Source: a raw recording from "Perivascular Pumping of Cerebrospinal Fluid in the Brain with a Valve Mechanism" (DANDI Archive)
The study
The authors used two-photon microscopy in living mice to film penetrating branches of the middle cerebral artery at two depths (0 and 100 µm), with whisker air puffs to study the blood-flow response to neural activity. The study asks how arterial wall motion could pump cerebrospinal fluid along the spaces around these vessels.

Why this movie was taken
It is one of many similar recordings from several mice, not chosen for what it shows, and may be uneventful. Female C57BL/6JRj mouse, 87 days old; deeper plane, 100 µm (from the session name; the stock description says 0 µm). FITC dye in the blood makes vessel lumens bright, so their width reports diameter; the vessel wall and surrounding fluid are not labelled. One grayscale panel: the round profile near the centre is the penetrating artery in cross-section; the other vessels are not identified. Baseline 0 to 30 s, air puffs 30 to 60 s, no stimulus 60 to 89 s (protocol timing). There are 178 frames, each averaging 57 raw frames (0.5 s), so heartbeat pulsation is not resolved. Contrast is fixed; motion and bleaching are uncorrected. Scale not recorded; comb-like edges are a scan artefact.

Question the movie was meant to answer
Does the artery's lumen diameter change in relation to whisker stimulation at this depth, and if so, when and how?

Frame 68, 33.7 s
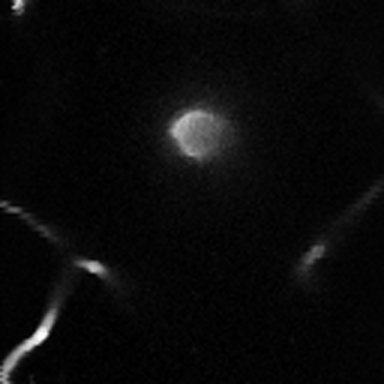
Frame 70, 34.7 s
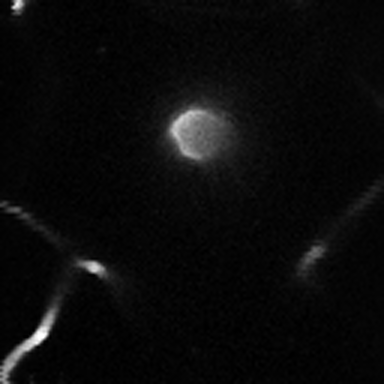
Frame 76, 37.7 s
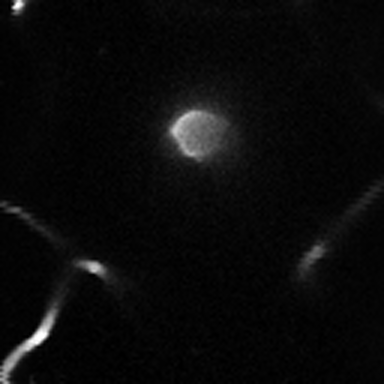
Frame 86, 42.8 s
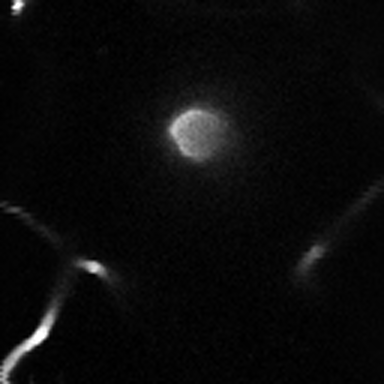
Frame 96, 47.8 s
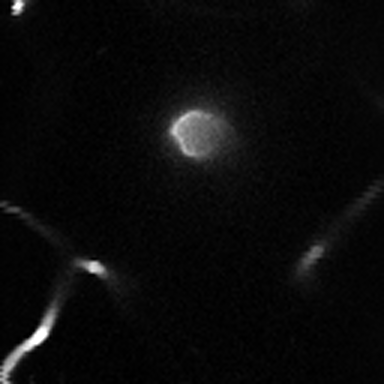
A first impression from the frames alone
The capillary's apparent shift runs across, not along, the direction in which the artery would push it. In the frames the bright part of this capillary slides a little along the vessel's own path and its shaft dims by 10 to 20% at each arterial dilation, partly reversing each time. The vessel runs roughly at right angles to the line joining it to the artery, so simple outward pushing should move it sideways off its path. Sliding along the path with dimming is what an oblique vessel would show if the tissue moved in depth through a fixed focal plane. Inference: arterial dilation may be accompanied by axial movement of the cortex, which the notes treat only as an alternative to pushing. A change in red-cell content along the capillary could also shift its brightest point. If real, axial motion matters for models of perivascular fluid that assume purely radial wall motion.

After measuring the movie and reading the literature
Capillary "slide" is mostly sideways image motion
At four of four artery dilations in one recording a distant capillary appears to slide along itself, but most of this probably comes from the picture shifting sideways by about a quarter of an original pixel, and the movie cannot show whether the brain also moved in depth.

The test that would decide whether the cortex moved in depth, a z-stack with a static tissue label and a movement record, cannot be run on these data. What follows concerns one capillary, one mouse, one recording and four dilations.

When the whiskers are puffed the penetrating artery widens four times, its area reaching 16-24% above baseline. At four of four dilations the capillary's bright part slides 0.8-1.3 movie pixels along its path. The first reader was right about that. But the spot and shaft also move 0.4-0.8 pixels across the path, toward the artery, in four of four. A picture shifting left would do both to a vessel lying at 45 degrees. All six features measured, on both sides of the field, move left in all four events, though unevenly.

Subtracting the median shift of three far-side vessels removes the across-path motion and leaves 0.27, 0.81, 0.34 and 0.46 pixels along the path. Uneven dimming also biases tracking. Simulating each event's own shift and dimming reproduces 63-85% of the slide and leaves 0.13, 0.50, 0.20 and 0.19 pixels, above the largest baseline fluctuation in one of four. A planted slide is recovered correctly.

Several measurements go against this reading. The leftover is positive every time. Two of six possible references, the left branch and left junction spot, move so little that, used alone, they would leave most of the slide unexplained (mean 0.71 and 0.82 pixels). The shift is therefore not perfectly rigid, and some deformation or depth motion may be mixed in.

Depth motion as the main cause is less likely. After alignment the tail does not brighten as the shaft dims, and in four of four non-dilated windows examined after stimulation began the residual slide persists while the shaft is brighter than baseline. The shaft dims relative to preceding frames in three of four dilations, not all. Changed red-cell content or slow focus drift could contribute; neither was tested directly.

A common shift at dilation appears in none of four other recordings measured; in three of them some vessels move outward instead. Frame averaging cannot create a shift lasting several seconds, but missing motion correction leaves one in, and averaging could smooth red-cell changes into dimming.

The record does not mention the effect; the source article was unreadable. The nearest paper opened, PMC7441569, already describes tissue displacement with dilation and vertical brain motion up to 5 µm as a confound. Nothing new is established beyond an untested leftover. Frames should be registered before tissue mechanics are read from capillaries.

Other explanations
1. DEPTH MOVEMENT AT EACH DILATION (first reader): about 30% as a small extra component, about 10% as the main cause. Decisive test cannot be run. For: leftover slide positive in 4 of 4; larger with 2 of 6 references; shaft dims more than tail; the left junction spot departs from the shift. Against: after alignment the tail does not gain (0.89-0.98) while shaft and spot fall (0.84-0.97); shaft width 0.975, 0.999, 1.010, 1.069 of pre with 3% baseline scatter, so only 1 of 4 hints at defocus; in 4 of 4 non-dilated windows after the first dilations the residual slide persists (0.40-0.71 px) while the shaft is brighter than baseline (1.06-1.20). Residual slide versus brightness: r = 0.11 overall, -0.26 on the fast timescale; the second figure is weakly in its favour.
2. SLOW DEPTH DRIFT (about 50%, compatible with the main explanation): lasting changes in top-left vessel (2.0x), left junction (+16%) and tail (+12%). Not separable from lasting blood changes.
3. RED-CELL OR PLASMA CHANGE as the source of dimming (about 50%): a neighbouring capillary varies by 33% at baseline and the artery core does not dim. Red cells unresolved; untested.
4. RADIAL PUSH (under 5% for this capillary): raw motion is toward the artery in 4 of 4. An incompressible in-plane push would be about 0.23 px outward; corrected across-path motion averages -0.02 px. A smaller push is not excluded, and a push on the left vessels could slightly inflate the leftward reference.
5. RANDOM NOISE (under 3% for the raw slide): fast correlations exceed all circular shifts, with only four events. For the leftover slide noise is a real possibility (1 of 4 above the baseline maximum).

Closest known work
Nearest: PMC7441569 (Kedarasetti 2020), opened. Two-photon arteriole dilation with tissue displacement in awake mice, 21 vessels in 7 mice; radial tissue motion 20-80% of wall motion. Methods report tissue leaving the imaging plane and vertical brain motion up to 5 µm in some cases, and filter traces for it. Same: tissue displacement with dilation, and depth motion known as a confound. Different: neuronal processes, locomotion, motion relative to the arteriole. Left as new here: nothing established; only an untested leftover slide in one capillary.
PMC7318612 (Ryan 2020), opened: z shifts of several microns in behaving mice measured from dye-filled vessels against a reference volume. Same: vessels report depth. Different: synaptic imaging, and it has the volume missing here.
PMC9107702 (poroelastic vasodilation model): abstract only, not opened.
PMC12567072 (endfoot valves): opened for search terms; modelling.
PMC10509587 (source paper): tried, unavailable.

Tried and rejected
A check returned no output and was rerun as a check. The first automatic artery area for rec_16006593 was wrong (merged regions), so its slopes in a check are discarded; area and event displacements were remeasured in a check. The top-left vessel's vertical displacement was discarded because the frame edge cuts it. Left-branch gain was unusable (baseline SD 33%). The shaft's along-axis displacement was not used because a straight line does not constrain it. Comb-offset change: tested, not found. Radial push on this capillary: tested, not found. Saturation on the capillary: tested, none. Effect of display and averaging: frames are averages of 57 raw frames, enlarged 3x, uncorrected for motion. The averaging blurs faster motion and red-cell shadows and could turn red-cell changes into smooth dimming, but is identical in every frame and so cannot by itself create a shift lasting several seconds at dilations. Lack of motion correction is what leaves the shift in. A residual of 0.04-0.17 raw pixel was read from interpolated data. Raw frames were not available to recheck. The capillary was picked by the first reader from this movie, so its selection is not blind.

